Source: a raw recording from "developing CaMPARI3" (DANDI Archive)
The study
CaMPARI is a fluorescent calcium sensor that violet light converts permanently from green to red while calcium is high. Its fluorescence also dims reversibly on binding calcium, opposite in sign to GCaMP. The authors expressed CaMPARI1 and candidate variants in mice with viral vectors and compared them by two-photon imaging of living visual cortex.

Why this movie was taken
One of many recordings made to compare variants. Mouse phpV15-3 (P60) received variant 15 by retro-orbital injection of a PHP.N-capsid virus. Imaged at 950 nm, 80 µm deep by the recording's name, during visual stimulation; stimulus type and timing are not stored. Left: fluorescence, darker when calcium rises. Right: same area, fall below each pixel's 85th percentile in this clip, in units of estimated noise; whiter means more dimming. The clip runs 0 to 59.6 s, 150 frames, 0.4 s apart, each averaging 12 raw frames (30 Hz), smoothed. It is a 172x172 px crop of a 512x512 field, enlarged 2-fold; crop and excerpt were chosen using the authors' traces, so not a random sample. No scale. Motion and bleaching are uncorrected; noise mottle, tissue movement, bleaching, stray light or vessel shadows can also show. No structures are labelled.

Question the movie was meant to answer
Does this variant's fluorescence change during visual stimulation in living cortex, and if so where, when and how strongly?

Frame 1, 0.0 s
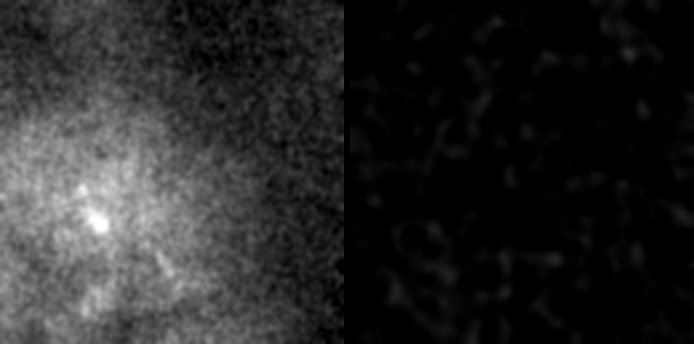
At 80 µm depth, this patch of living visual cortex probably lies in layer 1, where few cell bodies sit among apical dendrites of deeper pyramidal cells, incoming axons and astrocyte processes. Neurons that received the virus carry CaMPARI variant 15. When they fire, or when synapses drive their dendrites, calcium enters through voltage-gated channels and NMDA receptors, binds the sensor's calmodulin domain and dims its fluorescence; pumps and exchangers then clear calcium and the fluorescence recovers. The experiment asks whether visual drive lowers this variant's fluorescence enough to detect, and in which structures.

Most of the sensor signal here is a diffuse haze, consistent with neuropil too fine to resolve. One compact bright body and a short, thin process stand out. No dark nucleus is clear in the body, which could be the cap of a small soma, perhaps a layer 1 interneuron, or a thick dendrite seen end-on. The tissue looks near its high-fluorescence state, probably with low calcium: the dimming map holds only faint, scattered flecks at noise level. Because bleaching also makes early frames brightest, this quiet start alone does not prove rest.

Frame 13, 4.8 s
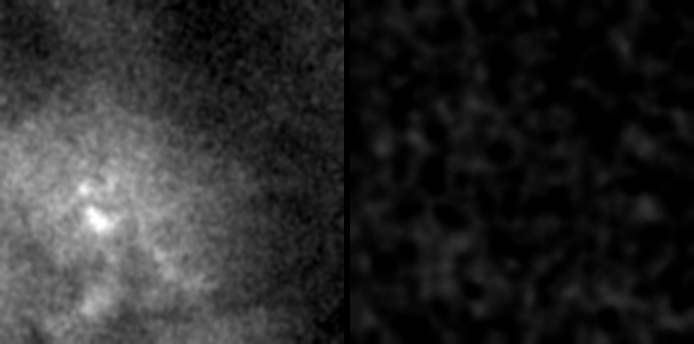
The compact body shows no calcium rise over these five seconds: its fluorescence stays within about 3% of its starting level. Weak patches of dimming in the neuropil fade or shift within a frame or two, and none keeps the shape of a dendrite or cell, as expected of noise rather than of calcium in one structure.

At 4.8 s a faint dimming spreads across much of the tissue, after a quieter map at 4.0 s; the haze loses about 2% of its brightness. Many axons and dendrites taking up a little calcium together could produce this, since their signals blend. So could a brief rise in local blood volume, which absorbs light and dims even calcium-insensitive GFP in mouse visual cortex (PMC12119086). The tissue does not slide sideways, and the small outline changes of the body and thin process are within noise, so movement has little support here. The body itself stays bright. Only dimming that lasts or builds would support a neuropil response.

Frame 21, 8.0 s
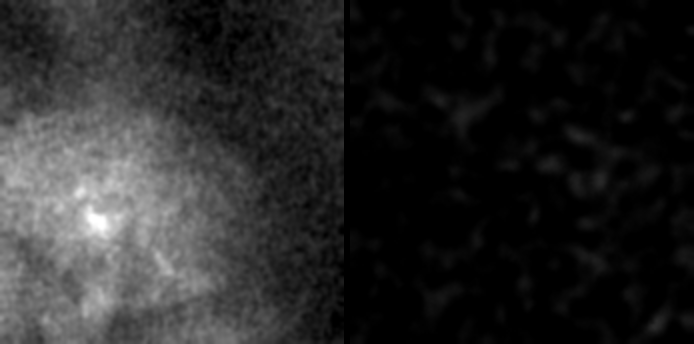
The neuropil may have taken up a little calcium together and then cleared it. The faint dimming present at 4.8 s deepens at 5.2 s, when the haze is about 3% below its 4.0 s level, weakens by 6.0 s and is gone by 7.6-8.0 s. Because it builds and then fades over two to three seconds, it is better evidence for a response than the earlier flickers. Many axons and dendrites active at once would give such diffuse dimming, and the slower return would reflect calcium removal by pumps and exchangers plus release of calcium from the sensor.

The evidence is still weak. The change reaches even the weakly labelled tissue and outlines no process or soma, so shading by a local rise in blood volume could also cause it. The compact body keeps its full brightness while the haze around it falls, so it does not share any calcium rise, and a loss of focus large enough to darken the whole field is unlikely. With no stimulus times, a link to vision cannot be made.

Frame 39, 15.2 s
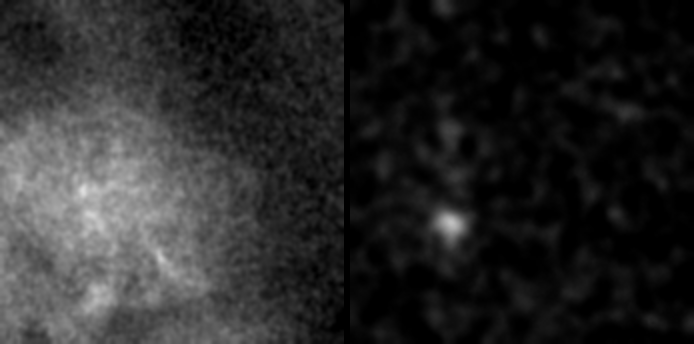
The compact body takes up what is probably a large calcium load, the first strong, localised candidate response here. It starts to fade at 14.4-14.8 s, and by 15.2 s has lost about three fifths of its brightness above the surrounding haze; the dimming map shows a compact spot at its place, far stronger than the earlier flecks. A burst of spikes in a small soma, or a dendritic calcium spike in a thick dendrite, could open enough voltage-gated channels to dim the sensor this fast.

The neuropil is quiet at 10.4-11.6 s, dims faintly around 13.2-13.6 s and then dims by about 2% alongside the body at 15.2 s, perhaps from shared input or shared shading by blood. Bleaching cannot explain so abrupt a local loss.

The nearby process and the small spot above the body keep their contrast and the tissue does not slide sideways. A depth shift should fade such fine structures at least as readily, so local calcium is the better explanation, although a body lying just at the edge of the focal plane could still move out alone.

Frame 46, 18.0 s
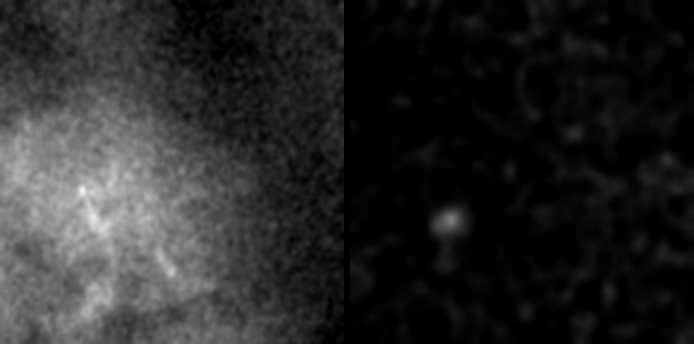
The compact body passes its calcium peak and begins to recover, as a cell would while pumps and exchangers clear calcium and the sensor releases it. The dimming is deepest at 15.6-16.0 s, when about four fifths of the body's brightness above the haze is gone, stays near that level through 17.2 s, and eases clearly by 18.0 s, with about half regained. A fall in about one second, a plateau and then a slower rise suit a train of spikes or a sustained dendritic calcium spike, with calcium unbinding slowly: CaMPARI1, this variant's parent, releases calcium at only about 0.3 per second (PMC6202339). The variant's own rate is not known here.

The signal returns as an oblique remnant lying along the body's own long axis, toward the small spot above it, as expected if the core rises out of the haze before the margin. The spot and the neighbouring process keep their contrast within noise, which argues against a depth shift as the main cause. The weak tail of dimming below the body is too faint to show calcium in a connected process. The neuropil's dimming fades, so the sustained response is local.

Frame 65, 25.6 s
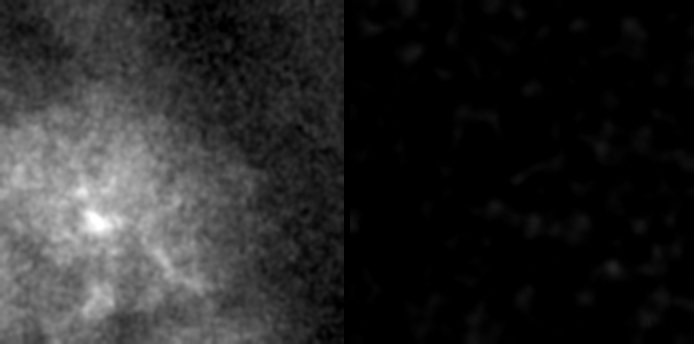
The compact body finishes clearing its calcium load by about 20.8-21.2 s and then stays at its bright, low-calcium level through 25.6 s. The return is gradual: about three quarters of its brightness above the haze is back at 19.2 s, and a trace of dimming persists to 20.4 s. Full recovery rules out bleaching or permanent loss of sensor.

The rise follows a smooth curve with a time constant of roughly 1.7 s, much slower than the onset. This asymmetry is what calcium extrusion plus slow calcium release from the sensor should give, and is less natural for tissue simply drifting out of and back into focus. The body brightens in place, and nothing else in the field changes with it beyond noise: the neighbouring process and the spot above fluctuate as much while the body is steady.

The neuropil shows only shifting flecks and small drifts in overall brightness, so no sustained response to visual drive is detectable here.

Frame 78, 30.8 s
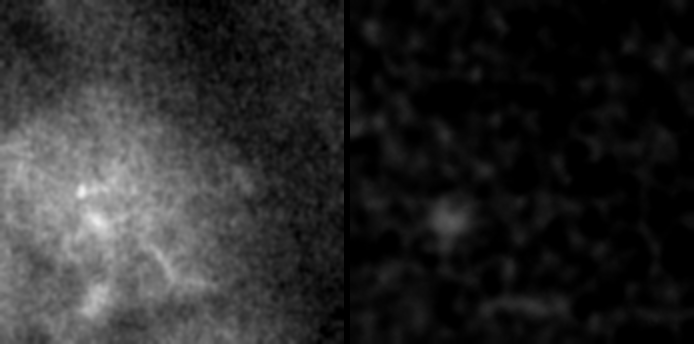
The compact body begins a second dimming between 30.0 and 30.8 s, weaker so far than the one near 15 s: about a third of its brightness above the haze is lost. Before it, the tissue settles into its quietest state. Dimming nearly vanishes by 28.0-29.2 s, when the body and the neuropil both sit near the top of their fluorescence range. Such a late high point fits low calcium and shows that bleaching has cost little signal.

A burst of spikes or local dendritic calcium entry could dim the body this quickly. The neuropil falls by about 5% over the same 1.2 s, across strongly and weakly labelled tissue alike, so it may share input with the body, or blood-volume shading or movement may dim the whole field. The body's own loss, after allowing for the haze, is far larger than this shared fall. The small spot above the body brightens, but it varies as much when the body is steady, so it is poor evidence of a depth shift. Repetition shows the change is reproducible, not that it is visually driven.

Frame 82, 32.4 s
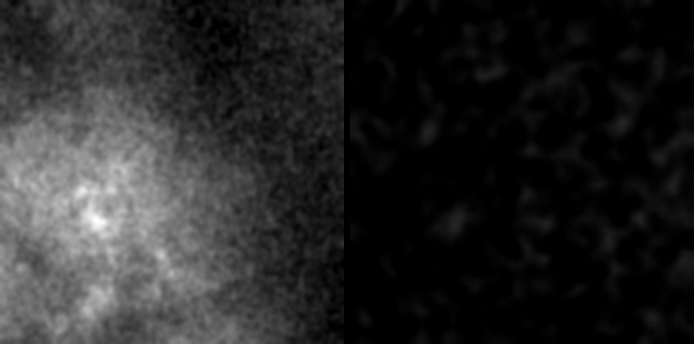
The compact body is recovering from its second episode but is only about halfway back. Its dimming peaks at about 31.2 s, with roughly two fifths of its brightness above the haze lost, then eases steadily through 31.6 and 32.0 s; at 32.4 s a weak, shrinking spot remains. Pumps and exchangers clearing a moderate calcium load, with the sensor then releasing its calcium, could give this gradual return after a faster fall.

The neuropil around the body brightens sooner, regaining about half of its loss by 32.4 s, so a modest shared calcium rise or shared shading remains possible, and the body's remaining dimming is a local signal on top of it. The neighbouring process and the spot above change appearance from frame to frame no more than they do while the body is steady, so they do not show the focal plane drifting. The band of dimming below has faded by 31.2 s and probably was not part of a connected response.

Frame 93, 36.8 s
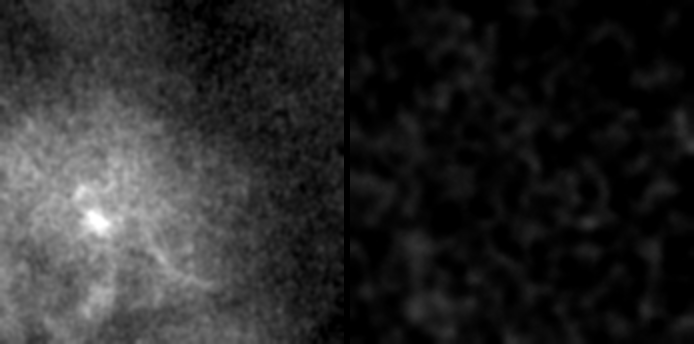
The compact body completes its return to low calcium: a small residue of dimming remains at 33.2-33.6 s, is nearly gone by 34.4 s, and by 35.2 s the body is back near its full brightness. The moderate load of the second episode has therefore been cleared.

From 36.0 to 36.8 s the neuropil dims by about 3%, most in the more strongly labelled tissue. Many fine axons and dendrites taking up a little calcium together could cause this, as could shading by a local rise in blood volume. The body does not share it, staying bright and compact, so it shows no calcium rise.

This separation matters for the earlier episodes. A field-wide fall like those that accompanied the body's dimming can occur without it, so whatever darkens the haze is not enough to dim the body. The neighbouring process looks longer and thinner at 36.8 s, but its contrast stays within its usual noise.

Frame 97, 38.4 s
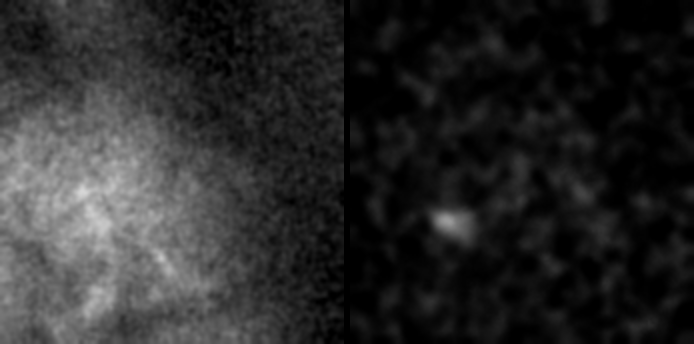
The compact body begins a third dimming, steeper than the second: it stays bright to 37.6 s, fades slightly at 38.0 s, and by 38.4 s has lost more than half of its brightness above the haze. A burst of spikes or a dendritic calcium spike could load a small soma or thick dendrite with calcium, and dim its sensor, within a few tenths of a second.

An oblique streak is left where the body was, lying along the body's own long axis, as expected when the margin sinks into the haze before the brighter core. The neighbouring process looks shorter but loses no contrast beyond noise, and the tissue does not slide sideways by more than a fraction of the body's width, so local calcium remains the better explanation than a depth shift. The neuropil, partly recovered from its fall at 36.4-36.8 s, starts to dim again with the body. Onsets roughly 16 and then 8 s apart could follow a repeated stimulus, changes in the animal's state or the cell's own firing.

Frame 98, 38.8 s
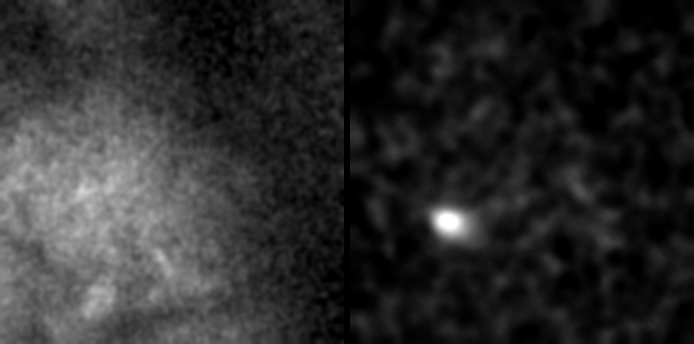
The compact body's third dimming deepens sharply within 0.4 s. Its fluorescence sinks almost completely into the surrounding haze, and its spot on the dimming map goes from moderate to near the top of the scale. A burst of spikes or a dendritic calcium spike still letting calcium in could do this, but erasing most of the body's contrast needs calcium high enough to bind most of its sensor. That is possible: CaMPARI1 loses about 85% of its fluorescence on full calcium binding (PMC6202339), though the variant's own range is not known here.

The neuropil dims further over the same step, by about 1%, so shared input or shared shading may accompany the response, but the body's loss is many times larger. The neighbouring process and the small spot above lose almost nothing by comparison. A loss of focus would be expected to fade these finer structures at least as much, so the loss looks local to the body. A small shift that moves only this body out of focus cannot be excluded. The dimming has not begun to recover.

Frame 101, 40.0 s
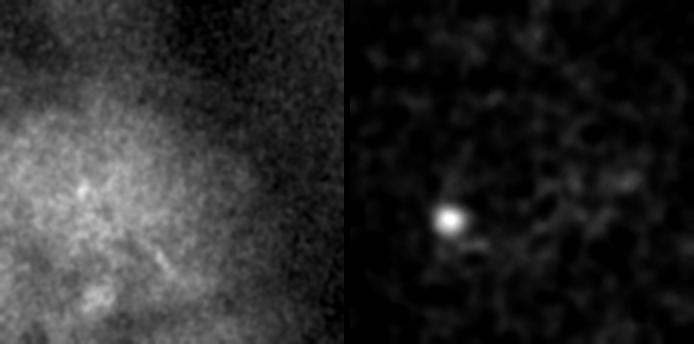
The compact body reaches its deepest dimming of the clip at 39.2 s, when nothing of it stands above the haze, stays near that level at 39.6 s and just begins to recover by 40.0 s. If calcium is the cause, pumps and exchangers are now overtaking entry, and the sensor is starting to release calcium. Only about a tenth of the body's contrast has returned at 40.0 s, so it has barely reappeared. The neuropil also brightens by about 2% over the same step, so part of the easing on the dimming map is the surrounding haze rather than the body clearing calcium.

The small spot just above the body and the neighbouring process keep their usual contrast while the body is invisible. These finer structures should fade too in a general loss of focus, so the local-calcium reading holds. Faint streaks of dimming beside the body are too weak to show calcium spreading along a process.

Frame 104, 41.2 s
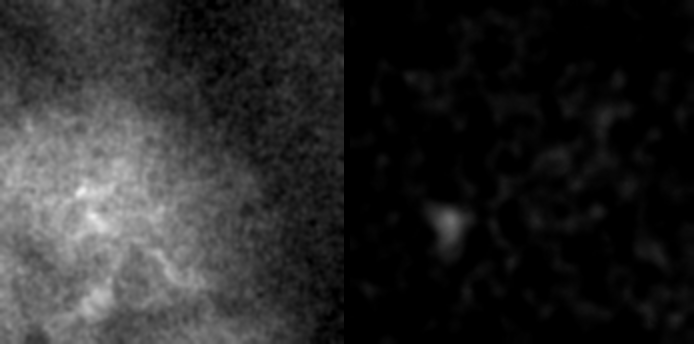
The compact body regains about half of its brightness over 1.2 s, as a small soma or dendrite would if pumps and exchangers lowered its calcium and the sensor released it. The dimming eases in similar steps at 40.4 and 40.8 s and somewhat less at 41.2 s, where a substantial, wedge-shaped spot still remains. Unlike at 40.0 s, the returning fluorescence is now plain and well above the brightening of the haze.

The signal returns as an oblique streak because the body's core emerges first along its long axis, while the margin is still close to the haze. The wedge and its short tail are about what noise makes of a half-recovered spot, so they do not show calcium spreading along a branch. A thin strand between the body's neighbourhood and the broader structure below is visible at 41.2 s; it belongs to the resting anatomy rather than to a change in calcium or focus. The neuropil has largely returned to its usual level, giving no sign of a lasting widespread response.

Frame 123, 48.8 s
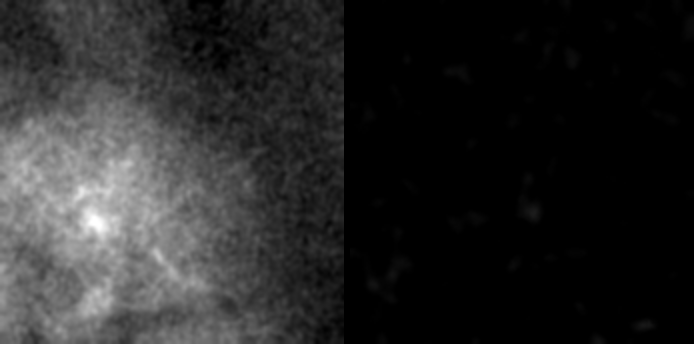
The compact body takes up calcium a second time before it has cleared the third load. Its brightness climbs to about two thirds of normal by 42.8 s, then falls again between 43.2 and 44.0 s, losing more than a quarter of its full contrast before recovering slowly through 46.4 s to reach near baseline at 48.0-48.8 s. Slow calcium release from the sensor alone cannot explain this, because it can delay a recovery but not reverse it. Calcium would have to enter again, perhaps through a few more spikes, while pumps and exchangers were still clearing the first load.

The new fall is as abrupt as the earlier onsets and the rise after it slower, the same asymmetry as before. The neighbouring process and the spot above stay within their usual noise. The neuropil dims only slightly, by less than 1%, so this re-entry is the most local change so far. By 48.8 s the neuropil is among its brightest, with little sign of bleaching and no sustained widespread response.

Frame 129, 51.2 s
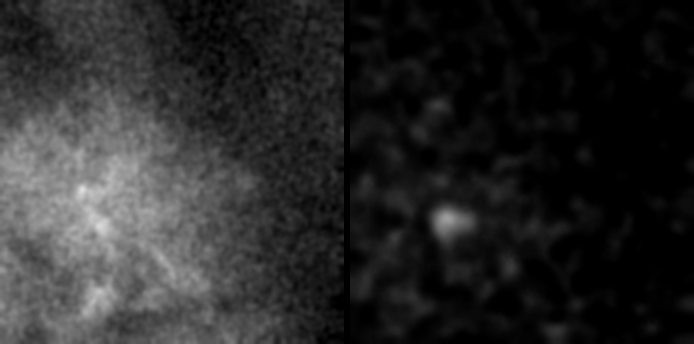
The compact body begins a fourth dimming from its bright, presumably low-calcium state. The tissue is quietest at 49.6-50.0 s, then the body fades by 50.8 s and steeply by 51.2 s, when about half of its brightness above the haze is gone. Calcium entry during a burst of spikes or a dendritic calcium spike could dim the sensor this fast. The neuropil falls by about 5% over the same interval, mainly in the more strongly labelled tissue, so shared input to its axons and dendrites, or shading by blood across the field, is possible.

Dimming first shows as a crescent along the body's margin and then fills in. The margin does run slightly ahead of the core, but the core is clipped at the top of the display range and the surrounding haze is falling at the same time, so this is weak evidence about where calcium rises first. The spot above and the neighbouring process stay distinct, giving no clear sign of a depth shift.

This onset comes about 12-13 s after the third, and 7 s after the re-entry within it, so the onsets do not follow a regular rhythm.

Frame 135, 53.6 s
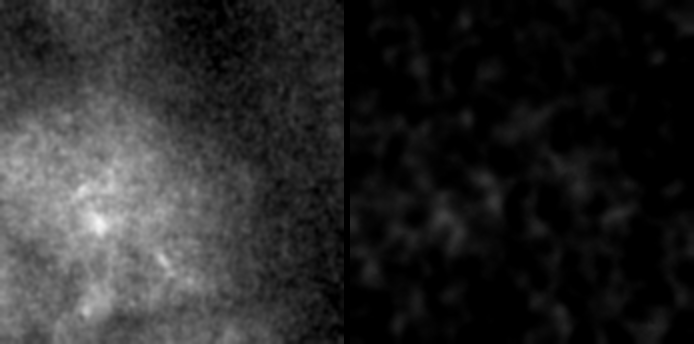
The compact body peaks in its fourth dimming and is clearing calcium, but does not get all the way back. The dimming is strongest at 51.6 s, when about two thirds of its brightness above the haze is gone; it eases at 52.0 s, and continues through 52.4 and 53.2 s, so that by 53.6 s the body has regained about three quarters of its normal contrast. A fast fall and a slower rise suit a brief burst of calcium entry followed by clearance and sensor unbinding. The remaining arch of dimming at 53.6 s, close to the mottle in strength, marks incomplete recovery rather than a second structure.

The neuropil dims with the body and lingers. At 51.6 s the haze is about 5% below its level before the onset, and it is still about 4% below at 53.2 s, with faint mottle spread widely on the map. This could be a longer shared calcium rise in axons and dendrites, or a change in blood volume, which would darken the whole field. The neighbouring process and the structure below change shape only within noise.

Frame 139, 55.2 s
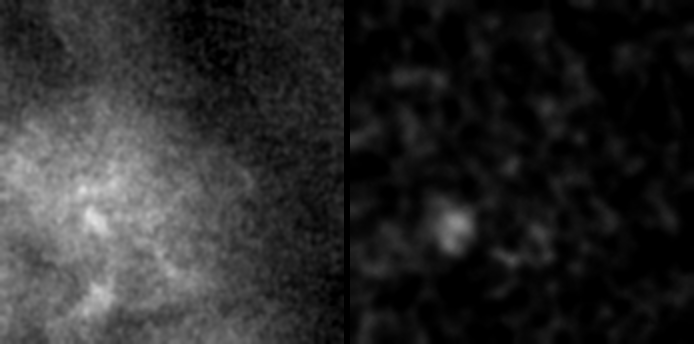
The compact body begins a fifth dimming before it has fully recovered from the fourth. At 54.0 s it has about four fifths of its normal brightness above the haze, probably with some calcium still bound to the sensor; it then dims slightly at 54.4 s and moderately by 54.8-55.2 s, while staying above the haze. Calcium entering over about a second, as during a few spaced spikes, could produce this gradual fall, and starting from a partly loaded sensor would make it look smaller.

The neuropil dims weakly, by about 1-2%, from a level that had not fully returned. A small streak of dimming at the upper end of the neighbouring process and the two-lobed shape over the body are both near noise, so they show neither calcium in that process nor a shift in depth. This onset follows the fourth by about 4 s, which makes a fixed stimulus rhythm less likely still.

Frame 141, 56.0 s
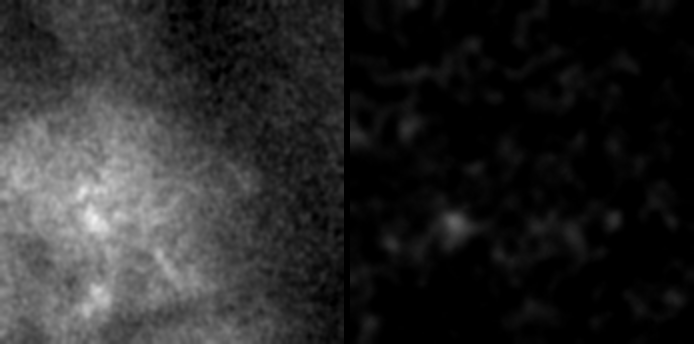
The compact body starts to recover from its fifth dimming, as a small soma or dendrite would if pumps and exchangers began to outpace calcium entry and the sensor released its calcium. The dimming eases only slightly by 55.6 s and a little more by 56.0 s, when about two thirds of the body's normal brightness above the haze has been regained. The neuropil brightens by nearly 2% as well, which accounts for part of the easing on the dimming map, so a small shared calcium rise or shared shading remains possible.

The streak of dimming near the upper end of the neighbouring process fades too, but that process varies this much while the body is steady, so its return says little. The wedge of dimming left over the body resembles the one at 41.2 s: a partly recovered spot shaped by noise, rather than uneven calcium within so small a compartment.

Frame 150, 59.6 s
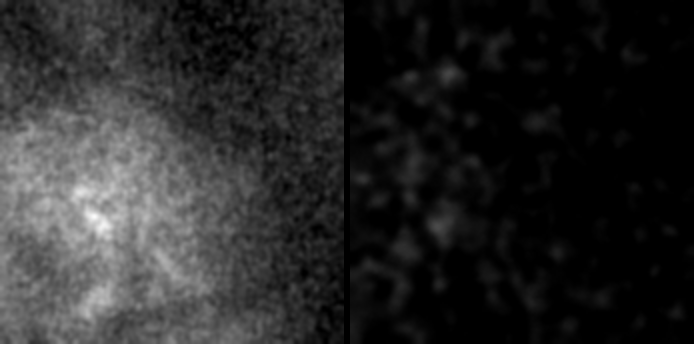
The compact body nearly completes its fifth recovery, presumably approaching low calcium. It is still partly dimmed at 56.8 s, with about a quarter of its contrast missing, and reaches close to its normal brightness by 58.4 s. The return takes about three seconds, compatible with calcium clearance and slow release from the sensor. So late a high point also shows that little sensor has been lost to bleaching or permanent conversion.

At 59.2-59.6 s the body starts to dim again, losing about a sixth of its contrast, while the neuropil falls by about 2%. This is probably the onset of another calcium entry, though the clip ends before its size or persistence can be tested.

Overall, the variant's signal dims reversibly and strongly at one compact structure in five completed episodes, each falling faster than it recovers, while nearby fine structures stay the same. Local calcium is the best explanation, but with no calcium-insensitive marker and no stimulus times, this movie does not establish a visual response.

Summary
Neurons in this superficial cortex, probably layer 1, carry variant 15, whose fluorescence falls when calcium enters during spikes or synaptic drive and returns as pumps and exchangers clear it. Most of the signal comes from unresolved neuropil; one compact body, perhaps the cap of a small soma or a thick dendrite, stands out.

The body dims and recovers five times: about 14.4-21 s, 30-34.5 s, 38-48.4 s, 50.4-54 s (incompletely) and 54.4-58.4 s. Within the third episode it dims again at 43.2-44.0 s, and another onset begins at 59.2 s. It falls within one to two seconds and recovers more slowly, over several seconds, as expected of bursts of calcium entry followed by clearance and slow release from the sensor; CaMPARI1 releases calcium at about 0.3 per second (PMC6202339). The neighbouring process and the small spot above the body keep their contrast when it dims, and the tissue barely slides sideways, so a depth shift is a less likely cause, though not excluded.

The neuropil dims by about 2-5% for two to three seconds with each main onset, and also at 4.8-6.0 s and 36.0-36.8 s, when the body stays bright. The body's late return to brightness, by 58.4 s, shows little lasting loss of sensor signal.

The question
The movie answers this partly. The variant's fluorescence does change in living cortex: the compact body is bright at 25.6 s, strongly dimmed at 38.8 and 51.6 s, and largely restored at 58.4 s. At its peaks it loses about 80% (15.6 s), 40% (31.2 s), nearly all (39.2 s) and two thirds (51.6 s) of its brightness above the haze, far above the noise on the dimming map; the fifth peak (55.2 s) is smaller. The neuropil gives no sustained response.

Local calcium is the best explanation for the body, because the loss is confined to it and falls faster than it recovers, but there is no calcium-insensitive marker to prove it. Whether vision drives it cannot be answered: stimulus times are missing, and onsets, counting the re-entry, come roughly 16, 8, 5, 7, 4 and 5 s apart. Since the crop was chosen for its activity, it cannot show how common such changes are.

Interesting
1. In the third episode the body's brightness above the haze vanishes (39.2 s). Either calcium nearly saturates the sensor or the body slips out of focus while its finer neighbours do not. I favour calcium, with moderate confidence. Fast volumetric imaging with a calcium-insensitive marker would distinguish them.

2. The third episode lasts far longer than the others and partly re-dims at 43.2-44.0 s. Renewed spiking could reload calcium before clearance finishes. I am confident of the pattern and fairly confident that slow unbinding alone cannot cause it. Simultaneous electrical recording, or a second calcium indicator with motion correction, would test it.

3. Weak field-wide dimming accompanies every main onset in the body, yet also occurs without it. Arousal or visual input might activate local axons and dendrites together, or raise blood volume, which dims even GFP in visual cortex (PMC12119086). Five coincidences are too few to exclude chance, and confidence in a neural link is low. Tracking running and pupil size alongside a GFP control, with and without visual stimuli, could separate these.

